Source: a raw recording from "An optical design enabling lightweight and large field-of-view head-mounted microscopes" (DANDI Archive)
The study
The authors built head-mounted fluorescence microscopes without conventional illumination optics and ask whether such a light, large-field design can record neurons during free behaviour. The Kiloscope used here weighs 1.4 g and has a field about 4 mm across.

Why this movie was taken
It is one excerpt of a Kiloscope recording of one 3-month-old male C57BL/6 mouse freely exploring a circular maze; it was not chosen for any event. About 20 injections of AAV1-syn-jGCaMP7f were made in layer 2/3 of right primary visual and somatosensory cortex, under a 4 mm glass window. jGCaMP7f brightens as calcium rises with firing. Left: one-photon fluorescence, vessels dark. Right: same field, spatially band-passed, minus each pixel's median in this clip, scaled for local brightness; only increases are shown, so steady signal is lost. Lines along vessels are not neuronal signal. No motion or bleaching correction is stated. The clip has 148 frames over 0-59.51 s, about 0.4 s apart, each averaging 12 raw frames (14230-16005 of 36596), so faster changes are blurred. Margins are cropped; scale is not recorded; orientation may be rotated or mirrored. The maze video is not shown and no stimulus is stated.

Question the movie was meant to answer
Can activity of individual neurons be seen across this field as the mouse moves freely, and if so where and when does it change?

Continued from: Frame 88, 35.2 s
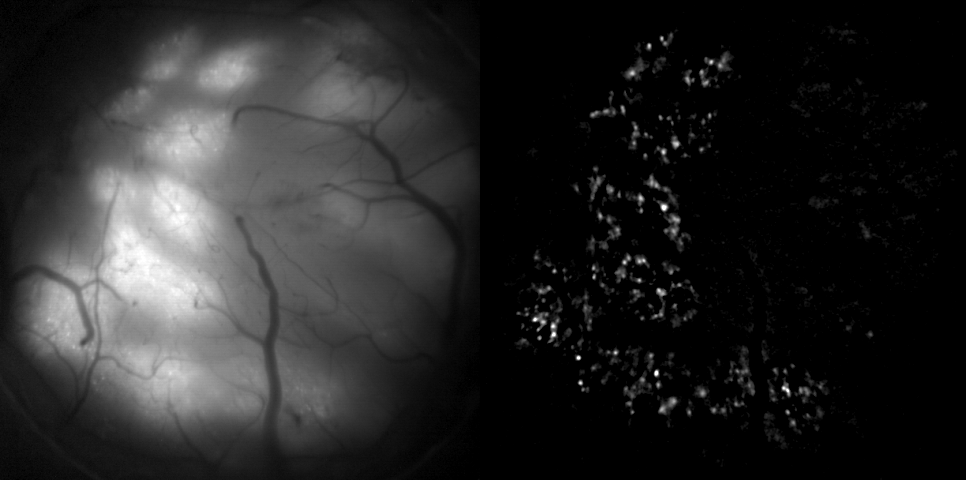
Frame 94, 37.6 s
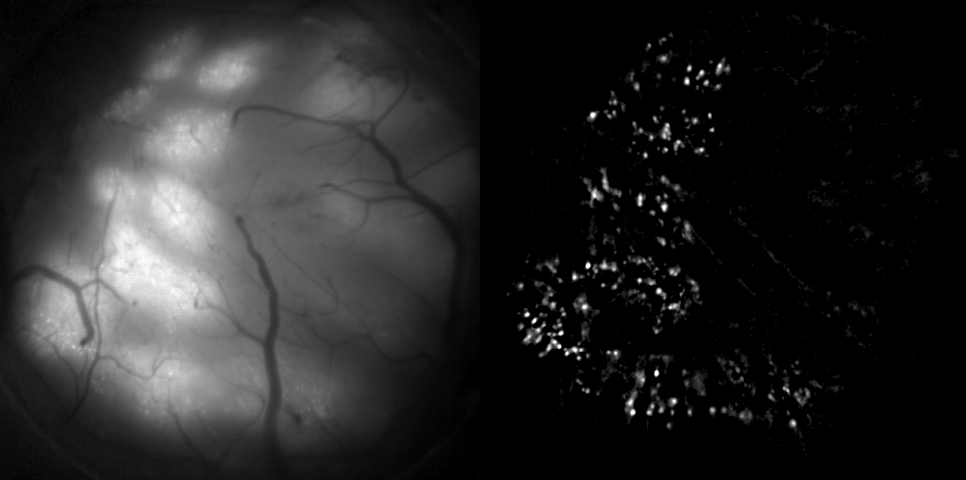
Layer 2/3 activity widens again, reversing the narrowing seen at 35.2 s. In the cortex enclosed by the curved vessel, compact sources strengthen from 36.0 s, and by 36.8 s a row along the patch's lower edge joins them and stays up, probably neighbouring neurons receiving shared input. The patch as a whole holds its fluorescence while weakly labelled cortex slips by 1–2%, so this rise is local. A source near where the thin branch crosses the curved vessel's side branch grows stepwise to 37.6 s, which fits calcium accumulating over repeated firing. Cells along the lower margin and a cluster in the upper labelled cortex also strengthen.

Not all cells follow: the bright neighbour between the thin branch and central vessel holds almost level, slipping only slightly by 37.6 s, and a small source below the curved vessel's tip splits, then fades by 37.6 s, while one near the lower edge stays bright throughout.

Many blurred patches become compact around 36.4–36.8 s; a small focus change cannot be excluded, but arterioles and tissue position are near their usual state then. Oblique arteriole lines return at 37.6 s as those vessels lighten by about 9%, after most of these sources were already up.

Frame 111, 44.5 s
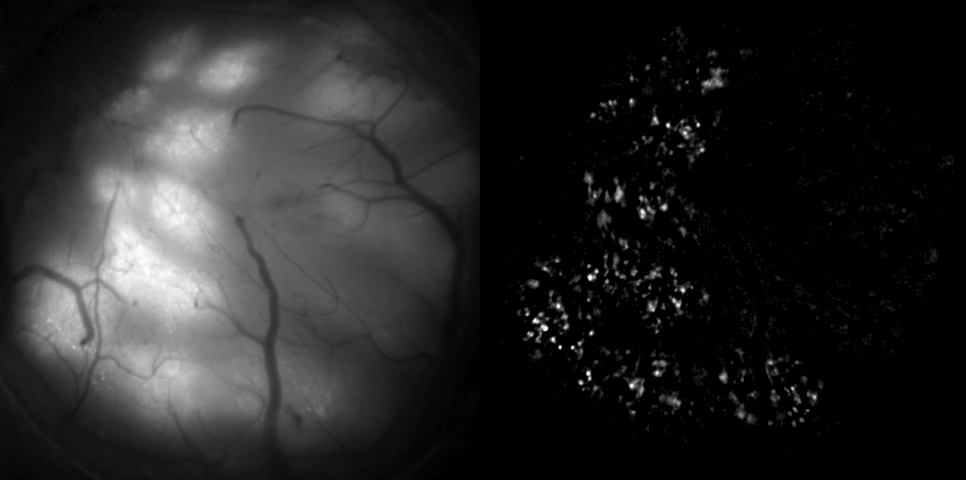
Layer 2/3 activity peaks and then thins out, before a different, weaker set of cells comes up. In the cortex enclosed by the curved vessel, the row along the patch's lower edge is strongest around 38.9 s and loses much of its signal by 41.3–42.1 s, which fits firing dropping below the rate of calcium clearance. A few neighbours stay bright, so probably only some cells kept firing. Two sources near the thin branch's upper end stay strong to 40.1 s and are much weaker by 41.3 s, while part of the row along the lower margin fades. The long-lasting source near the lower edge holds through 43 s and dips by only about a third by 44.5 s.

New activity follows: below the curved vessel's tip a compact source flares at 41.7 s and fades over two seconds, and a source between the thin branch and central vessel is bright at 43.3 s and still up at 44.5 s, as a cluster in the upper labelled cortex strengthens.

The arterioles darken by about 17% at 40.5–40.9 s, probably dilating, and bands return beside the thin branch as the enclosed patch dims by about 5%. Extra blood absorption may exaggerate the shared loss, but not these later, local rises.

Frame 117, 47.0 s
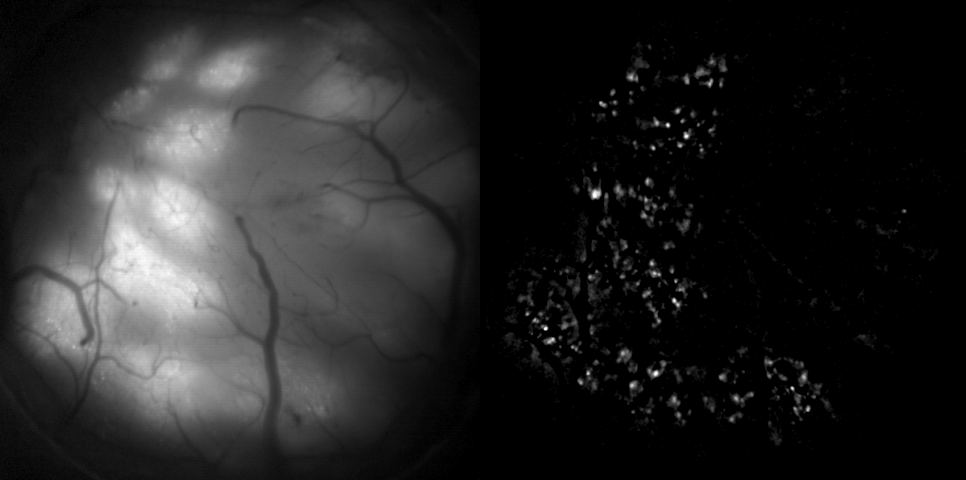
Layer 2/3 activity hands over locally while the strong group enclosed by the curved vessel declines. Its compact sources are bright until about 44.9 s, then weaken stepwise, leaving only a few by 46.6–47.0 s, as expected when calcium clearance outpaces entry. Near the thin branch's upper end, one source is strongest at 44.9–45.3 s and fades; a compact neighbour is visible by 46.6 s and becomes the brightest there at 47.0 s, probably a separate neuron starting to fire. A source at the outer edge of the upper labelled cortex peaks at 45.7 s and then dims, a brief transient, while the long-lasting source near the lower edge strengthens again to a peak near 46.1 s.

Diffuse bands build beside the curved vessel and thin branch from 45.7 s. They follow the arteriole tree, which stays 6–12% darker than usual from 44.5 to 47.0 s, probably dilated, so they are edges of its shadow and not rising neuropil calcium. The enclosed patch dims by about 6% between 46.1 and 47.0 s against 1–2% in weakly labelled cortex; local absorption may therefore exaggerate the enclosed group's loss. Small spots beside the far vessel from 45.3 s, one still visible at 47.0 s, could be sparsely labelled neurons, though a vessel-edge change cannot be excluded.

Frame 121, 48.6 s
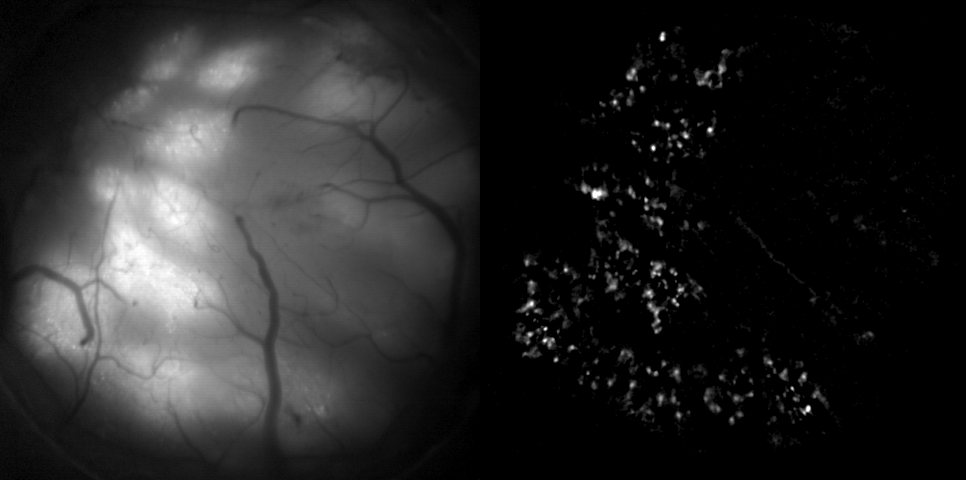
Layer 2/3 neurons near the thin branch's upper end take over as the strongest local group, continuing the handover seen at 47.0 s. The compact source there brightens further by 47.4 s and stays up through 48.6 s, longer than one brief transient should last, so repeated firing probably maintains its calcium. A neighbour on its outer side strengthens at 48.2–48.6 s and may be a second cell recruited later, or spread from the first. At the far upper edge, a lone source emerges at 47.8 s and is bright from 48.2 s, and beside the central vessel's base another builds from 47.0 s and stays up, while a source along the lower margin declines after 47.4 s.

Within the curved vessel's patch, compact sources on the outer side strengthen by 48.2–48.6 s, partly reversing the earlier decline. The diffuse bands around that vessel have mostly gone by 47.8 s and an oblique vessel line appears at 48.2 s, because the arterioles pass from darker than usual to about 6% lighter, probably narrowing. The patch regains about 6% of its fluorescence, part of which may be reduced blood absorption. The source near the thin branch spans the whole arteriole swing.

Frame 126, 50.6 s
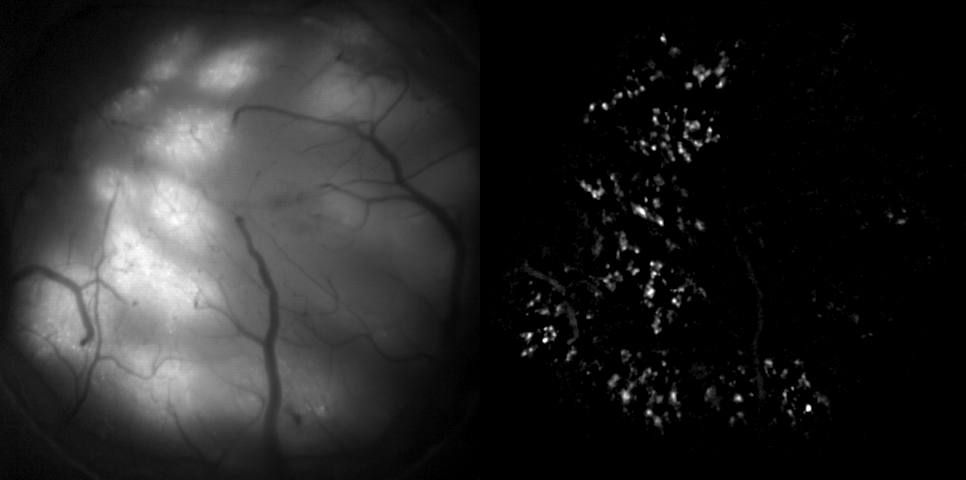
Layer 2/3 activity leaves the group near the thin branch's upper end and moves to neighbouring cortex. The strong source there dims stepwise from 49.0 s, to about 60% of its peak by 49.8 s and about half by 50.6 s, the gradual loss expected when firing slackens and calcium is cleared. Between that site and the top of the central vessel, a source builds from 49.8 s and becomes the brightest locally by 50.6 s; its elongated shape suggests adjacent cells or mixed neuropil. At the outer edge of the upper labelled cortex, a compact source peaks at 49.4–49.8 s and then weakens, while the cluster further inside gains members through 50.6 s. One source near the lower edge stays bright throughout, probably from repeated firing.

The enclosed patch loses many weaker sources near the curved vessel by 49.8 s, although a compact few persist. Thin oblique lines at 49.8–50.2 s mark arterioles about 7% lighter than usual; by 50.6 s they return to normal and the curved and central veins stand out instead, because the surrounding cortex has dimmed by 2–3%. The newest source rises against that dimming, and the thin-branch source was fading beforehand.

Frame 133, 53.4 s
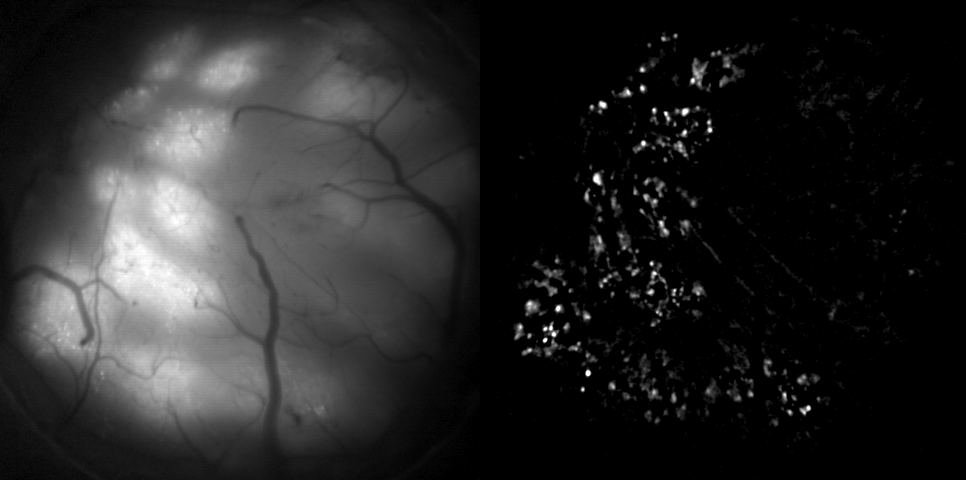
Layer 2/3 activity swings back to the cortex enclosed by the curved vessel while cells elsewhere quieten. Sources there multiply from 51.4 s and are strong by 52.6 s, remaining up at 53.4 s, probably through repeated firing of neighbouring neurons. Just beyond the vessel's tip, a compact source is faint at 51.0 s, bright by 51.4 s and sustained; a smaller neighbour joins by 52.6 s. Faint points in the raw view at this site support real cells.

The elongated source between the thin branch and central vessel fades from 51.4 s, to about half by 52.6 s and a third by 53.4 s, as a compact source near the thin branch's upper end becomes bright and persists. The row along the lower margin weakens into diffuse patches.

Oblique vessel lines appear at 51.4–51.8 s, vanish, then return at 53.4 s, because the arterioles alternate between about 10% lighter, 8% darker and 8% lighter than usual, probably narrowing and dilating within two seconds, while veins hold their darkness. The enclosed group strengthens from 51.8 to 52.6 s even as weakly labelled cortex dims by about 4%, and the source beyond the tip persists through both swings, favouring calcium signal.

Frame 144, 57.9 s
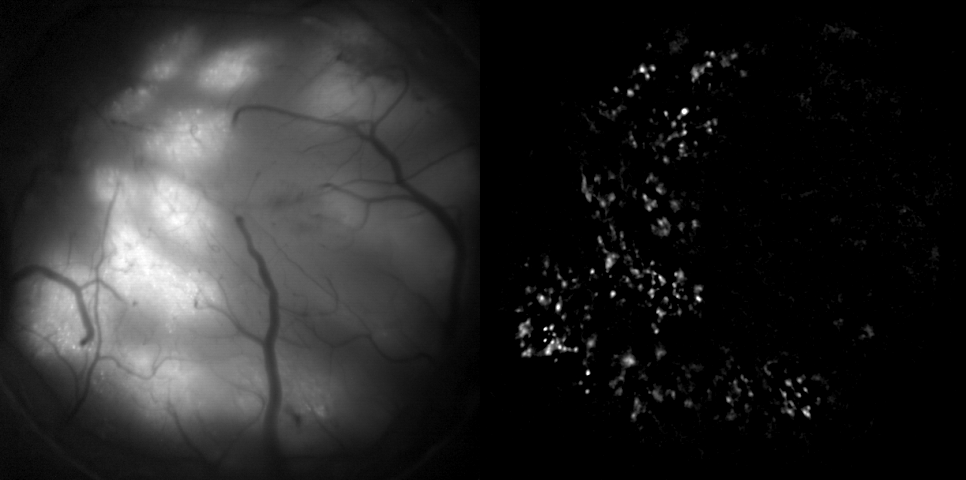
Layer 2/3 activity within the enclosed patch narrows to a few cells, then recruits others nearby. A tight cluster of about four compact sources near the curved vessel's tip stays bright almost throughout, while broader neighbours weaken by 55.1 s. A row along the patch's lower edge then appears at 57.1 s and is strong by 57.9 s, probably neighbouring neurons starting to fire. The persistent cluster suggests repeated calcium entry, although a lasting focus change could also hold it above the median.

Near the thin branch's upper end, the compact source fades gradually, to about 60% of its peak by 55.9 s and less than a quarter by 57.5 s, as expected when clearance overtakes entry. A source in the middle of the labelled cortex is strong at 55.9–56.3 s and then dims, while one at the outer edge of the upper cortex follows a similar course.

Oblique vessel lines come and go until 56.3 s as the arterioles lighten by about 11% at 53.8 s, recover, and lighten by 8% again at 55.9 s, probably changing calibre. Whole-field fluorescence changes by only a few per cent, with no sideways shift, so these swings hardly explain the staggered, local courses.

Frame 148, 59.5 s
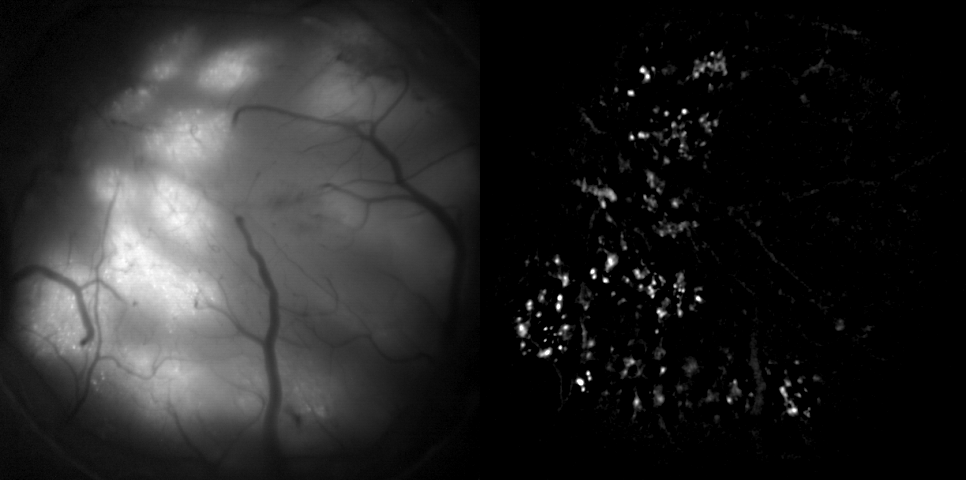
Layer 2/3 neurons trade roles again around the curved vessel. Just beyond its tip, a compact source appears by 58.7 s beside one already active and becomes the brightest there by 59.1–59.5 s. Faint points in the raw view at this site support real cells. Near where the thin branch crosses the curved vessel's side branch, a small source strengthens into a close pair from 58.7 s, probably two neighbouring neurons. Inside the patch, sources on the thin-branch side gain while the persistent cluster of four weakens.

The row at the patch's lower edge shrinks to one main source by 58.7 s, so my earlier reading of several neurons starting to fire there is less secure.

A streak builds along the thin branch from 58.7 s and oblique lines follow, as the arterioles lighten by 8–9%, probably narrowing, so the elongated source at the branch's upper end may be vessel and not neuron. The central vein's line at 59.5 s comes with slight dimming of the cortex.

Overall, compact sources with independent timing support local neuronal activity across labelled cortex, but many may combine cells, and the clip cannot link them to behaviour.

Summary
Layer 2/3 neurons of visual and somatosensory cortex admit calcium when they fire; jGCaMP7f binds it and brightens, then dims as calcium is cleared. Through the minute, activity never settled: compact sources rose and fell in changing combinations across the strongly labelled cortex. The patch enclosed by the curved vessel was bright at 0 s, fell within about 1–2.5 s, and returned repeatedly: at 12–15 s, 22–28 s, 30.8–33 s, 36–39 s and from 52.6 s. Near the thin branch's upper end, sources took turns, notably at 13–14 s, 27.5–28.7 s and 47–49 s. Two slower processes ran alongside. Whole-field fluorescence rose about 15% from 22 to 26.7 s, with a uniform 5% step at 23.9 s, peaked at 33.6 s and stayed above its starting level. A connected tree of thin vessels, probably arterioles, lightened and darkened together every 2–5 s, by 10–20%, while thick vessels, probably veins, held their relative darkness within a few per cent.

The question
Partly. Compact sources changed independently across the labelled cortex: close neighbours were only weakly correlated, and sources often rose while the field dimmed. The best evidence is local and outlasts arteriole swings: the middle source pair at 23–27 s, the thin-branch source at 46.6–50 s, and the source beyond the curved vessel's tip from 51 s, where the raw view also shows faint points. Sideways motion was negligible. Weakly labelled cortex showed almost none, so the whole 4 mm field was not demonstrated. Taking the field as about 4 mm, a typical source is roughly 40 µm wide, more than one soma, so single-cell identity is possible, not proven. Shared rises and losses also carry field-wide brightness and blood absorption. Free movement is stated, not shown, so timing cannot be tied to behaviour.

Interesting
1. The patch inside the curved vessel repeatedly regains activity, with partly different members. From 21.5 to 23.5 s it brightened over 8% against 2% in weakly labelled cortex, so the event was local. Recurrence is clear; shared input is a guess, since its sources were only weakly correlated. Longer recordings, correlation against distance and area mapping with whisker or visual stimuli would test it.

2. Thin vessels lightened as the field brightened, with thick vessels nearly unchanged and no displacement. Spontaneous vasomotion is one explanation; it is strongest in arterial walls in awake mice at 0.05–0.25 Hz (PMC12361817), somewhat slower than most swings here. Dilation with locomotion (PMC7556878) or a small axial focus change are others. Arteriole blood volume is favoured with fairly high confidence. Blood absorption alone can mimic fluorescence changes (PMC12119086). Maze video and a calcium-independent label would test it.

3. The uniform 5% step at 23.9 s reached weakly labelled cortex and vessel-covered regions, while arterioles darkened slightly. Field-wide neuropil calcium, as with arousal, or a change in illumination or focus could do this; confidence in either is low. Some single sources also stayed up for many seconds, such as two near the lower edge (about 4–14 s and 29–47 s). Repeated firing is likely, but unproven. An illumination monitor and two-photon imaging of the same cells would separate these.

